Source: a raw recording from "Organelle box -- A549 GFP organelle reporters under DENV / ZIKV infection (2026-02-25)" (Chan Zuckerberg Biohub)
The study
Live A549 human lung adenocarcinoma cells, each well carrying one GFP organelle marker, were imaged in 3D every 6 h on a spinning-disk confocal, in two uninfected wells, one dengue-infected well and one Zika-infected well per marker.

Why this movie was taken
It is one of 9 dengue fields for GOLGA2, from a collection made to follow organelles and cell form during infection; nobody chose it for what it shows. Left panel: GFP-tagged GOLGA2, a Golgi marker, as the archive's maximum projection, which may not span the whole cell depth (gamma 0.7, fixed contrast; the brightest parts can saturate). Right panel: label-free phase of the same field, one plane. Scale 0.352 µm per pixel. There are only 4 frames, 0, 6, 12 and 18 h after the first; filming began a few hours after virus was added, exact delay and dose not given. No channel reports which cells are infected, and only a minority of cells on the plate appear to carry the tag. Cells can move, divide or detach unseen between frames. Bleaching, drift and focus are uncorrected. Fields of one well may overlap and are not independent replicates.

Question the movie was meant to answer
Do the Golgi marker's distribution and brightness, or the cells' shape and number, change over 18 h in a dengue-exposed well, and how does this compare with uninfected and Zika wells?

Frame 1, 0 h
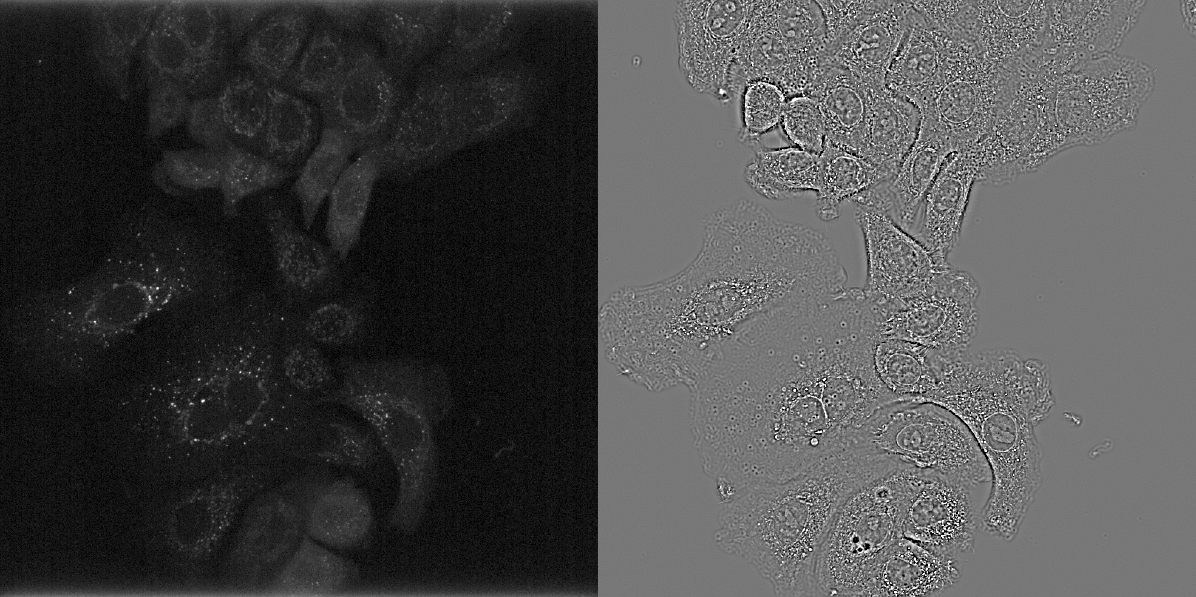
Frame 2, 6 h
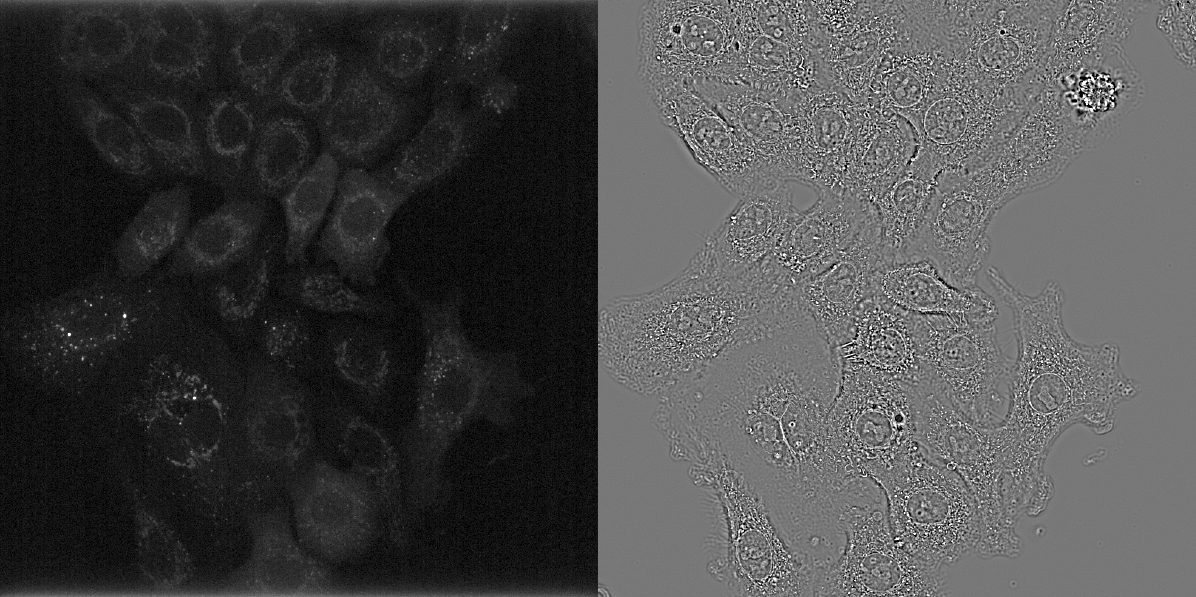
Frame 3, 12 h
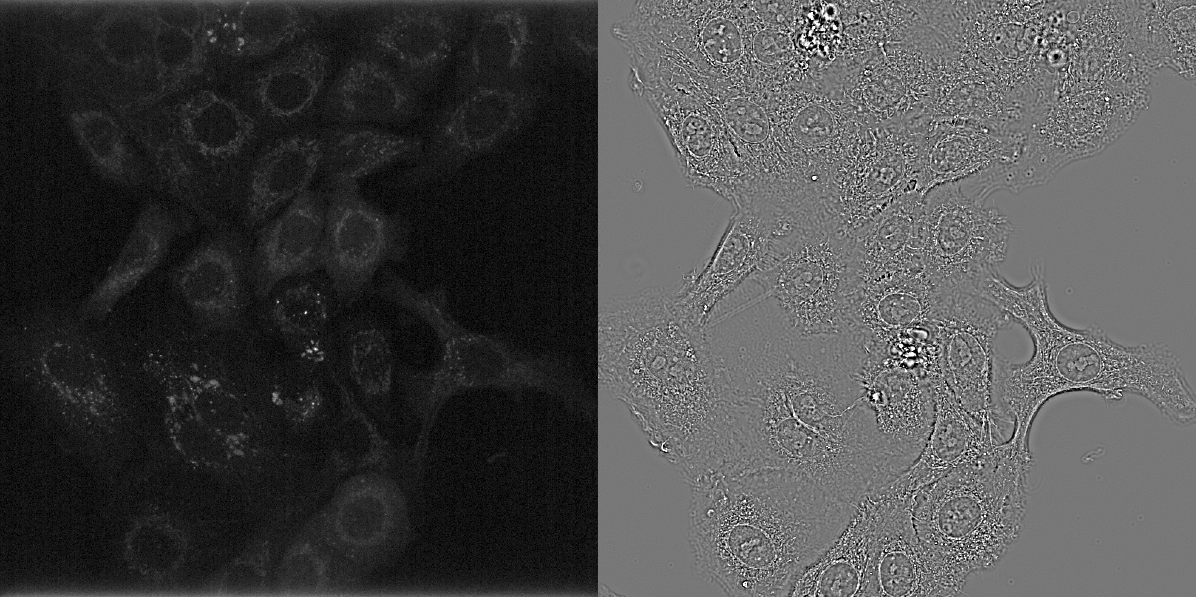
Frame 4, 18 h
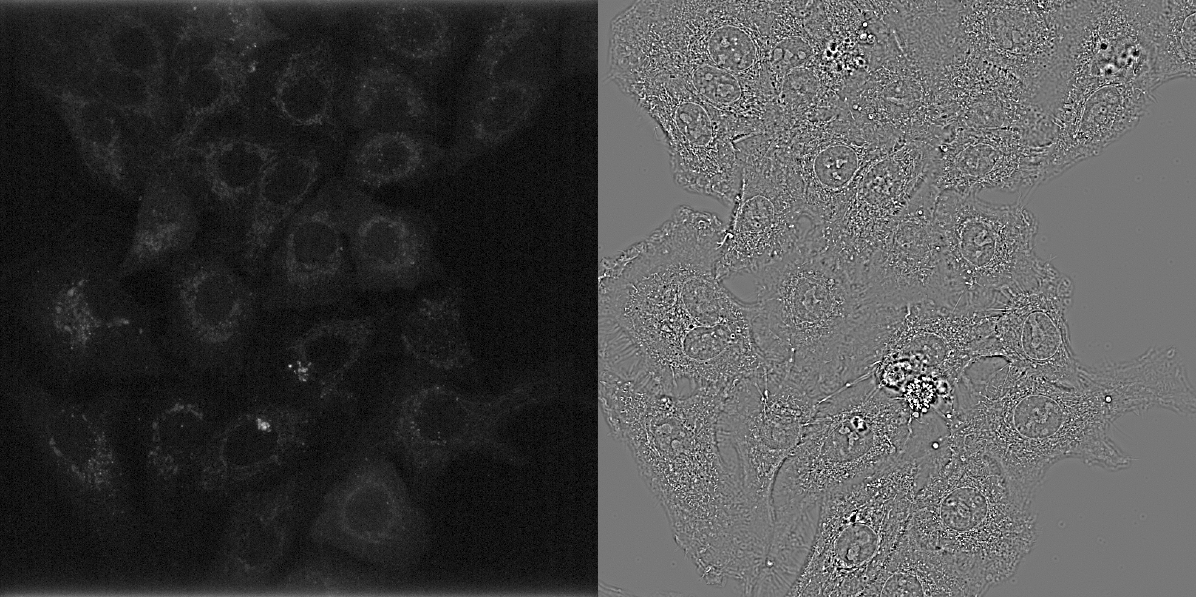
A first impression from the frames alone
Two neighbouring giants reorganise their punctate compartment asynchronously: scatter to strands to clumps in one, later dimming in the other. Seen: the binucleate giant has scattered puncta at 0 h, short curved juxtanuclear strands at 6 h and thicker separate clumps at 12 h. Its total punctate signal is steady and the outlying share falls from about 30% to 18% by 6 h (notes). The adjacent giant keeps scattered puncta to 6 h, then has about half the punctate signal at 12 h. Inference: cells sharing medium, virus dose and illumination do different things, so a cell-specific state is more likely than a field-wide cause. Candidates are Golgi ribbon reassembly after a spreading or mitotic disturbance, lysosome clustering, or different infection stages. The step from strands to clumps is not simple inward gathering and could be ribbon swelling or fragmentation. Sampled depth remains an alternative.

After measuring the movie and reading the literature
Two giant cells rearrange faint spots differently
In one dengue-exposed field, the faint green spots of one two-nucleus giant cell became fewer and thicker over 12 hours while those of its one giant neighbour faded, but one giant cell in an uninfected well also coarsened, more slowly and less strongly, and nothing here shows whether the spots are Golgi.

The tests that would name this compartment cannot be run here: no unlabelled giants, lysosomal dye, second Golgi marker, viral stain or full stack. What can be said is about shape and amount in two cells.

In the one binucleate giant, pinpoint spots at 0 h become short curved strands at 6 h and thicker clumps at 12 h. Objects fall from 49 to 24 and then 27; signal in objects above 3 µm² rises from 0.62 to 0.89 and then 0.79. This survives jittering of the hand-drawn zones, but nearly all the measured change is in the first interval; strands-to-clumps rests on visual shape. Total signal falls modestly, 79k to 66k. The claimed inward shift does not reproduce. My earlier 12 h figures included a debris clump and are withdrawn.

The one neighbouring giant loses 34% of its spot signal by 6 h and another 55% by 12 h. Its perinuclear ring is already mostly gone at 6 h, so it was not unchanged before fading. Both cells change, in different ways; identities at 18 h are uncertain.

Could the projection have made this? Partly. It may not span the cells, and spots widen slowly across the field and in most other movies. But sharp spots persist, and the neighbour in the same frames does not widen to 12 h. Bleaching is too small for the neighbour's loss.

Virus is not needed for coarsening in the single uninfected giant available: wide spots go from 6 of 81 to 16 of 76 by 12 h. It is an imperfect match, slower and weaker, and its object count hardly falls by 12 h. With one giant per condition, an effect of dengue on speed is untested. A binucleate giant in another field of the dengue well is replaced by a bright collapsed body by 6 h and cannot be compared.

The spots are small and individually weak beside tagged Golgi in sister movies, and faint puncta occur in ordinary cells next to brightly tagged ones. Against a background-granule reading, whole-cell spot signal at 0 h approaches the dimmest bright Golgi masses, and strands along the nuclei look Golgi-like. I infer endolysosomal background at about 50%, weakly tagged Golgi at about 35%, depth effects at about 10%.

The nearest opened paper shows GM130 dispersal after dengue or Zika at 48 h in fixed cells of other lines. Golgi dispersal in senescent cells and autophagic material in giant cancer cells are also known. Only the time order in a single giant is left, and it is one cell.

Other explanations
1. Weakly tagged Golgi elements coalescing in a binucleate cell (about 35%). For: curved strands beside nuclei; whole-cell signal near the weakest tagged Golgi; a giant in uninfected2_5 disperses a bright tagged Golgi. Against: small dim units, faint puncta in untagged-looking cells, no second marker.
2. Sampled depth, focus or flattening producing most of the apparent change (about 10%; may contribute to all). For: the maximum projection may not span the cell; spot width rises field-wide in the main movie and in most opened movies; ringed vesicles in the phase lamella vanish after 0 h. Against: sharp spots persist, and the neighbour in the same frames does not widen to 12 h.
3. Dengue-driven Golgi swelling/fragmentation or different infection stages (about 5%). For: GM130 changes at 48 hpi in other lines; the dengue-exposed giant coarsens faster than the uninfected one. Against: one uninfected giant also coarsens; no infection readout. With one giant per condition, a virus effect on speed is not testable.
4. Reassembly after division: under 5%; the cell looks flat and binucleate at 0, 6 and 12 h, though an unseen division is not strictly excluded.
5. Bleaching: rejected as the main cause of the neighbour's fall.
6. Cell-specific state: two cells in the same field do differ (2 of 2 change, in different ways), but nothing identifies a state.

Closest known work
Nearest opened: PMC8648732: dengue and Zika expand/fragment GM130-stained Golgi. Same: marker protein and viruses. Differs: fixed BHK-21, Vero E6 and mosquito cells, 48 hpi, NS1 co-stain, no giants or time-lapse.
PMC4661525 (opened): GM130 Golgi compact in young and dispersed in senescent fibroblasts. Differs: fixed cells, no coalescence over time.
PMC13455339 (opened): polyploid giant cancer cells have raised autophagy/LAMP1 expression and perinuclear p62. Differs: breast/ovarian, paclitaxel, no Golgi sequence in the passages read.
PMC8973892 (opened): autofluorescent granules in CD68-positive lysosomes mistaken for label. Differs: microglia.
PMC10941482 (opened): blocked Golgi unlinking gives binucleation. Differs: drug-synchronised cells.
PMC6199859 (opened): A549 polyploid giants after staurosporine; no Golgi passage found.
PMC6713163, PMC9263219 (not opened; search listing only): Golgi ribbon reviews.
Left as new: only the time order in single cells, puncta to strands to clumps, in one giant, with identity unknown.

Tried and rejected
My own a check values for the binucleate giant at 12 h (total 80k, outlying 0.45): rejected, because the zone included debris; replaced by a check. Outlying share: no stable inward shift under any definition. Phase overlap of puncta: z 1.3 to 8.4 in both giants and the uninfected giant, uninformative because shifts fall on empty lamella. Tracking to 18 h: two candidates with 11k and 23k, unresolved. Bleaching and gross defocus as sole causes: rejected. Noise inside zones includes puncta, so was not used for significance. A check's printout was cut off, so the largest-object comparison uses only main, DENV_4 and uninfected2_5. My first wording that the control is 'decisive' and the spots 'far dimmer' was too strong and is withdrawn. All zones and nuclei are hand-placed.

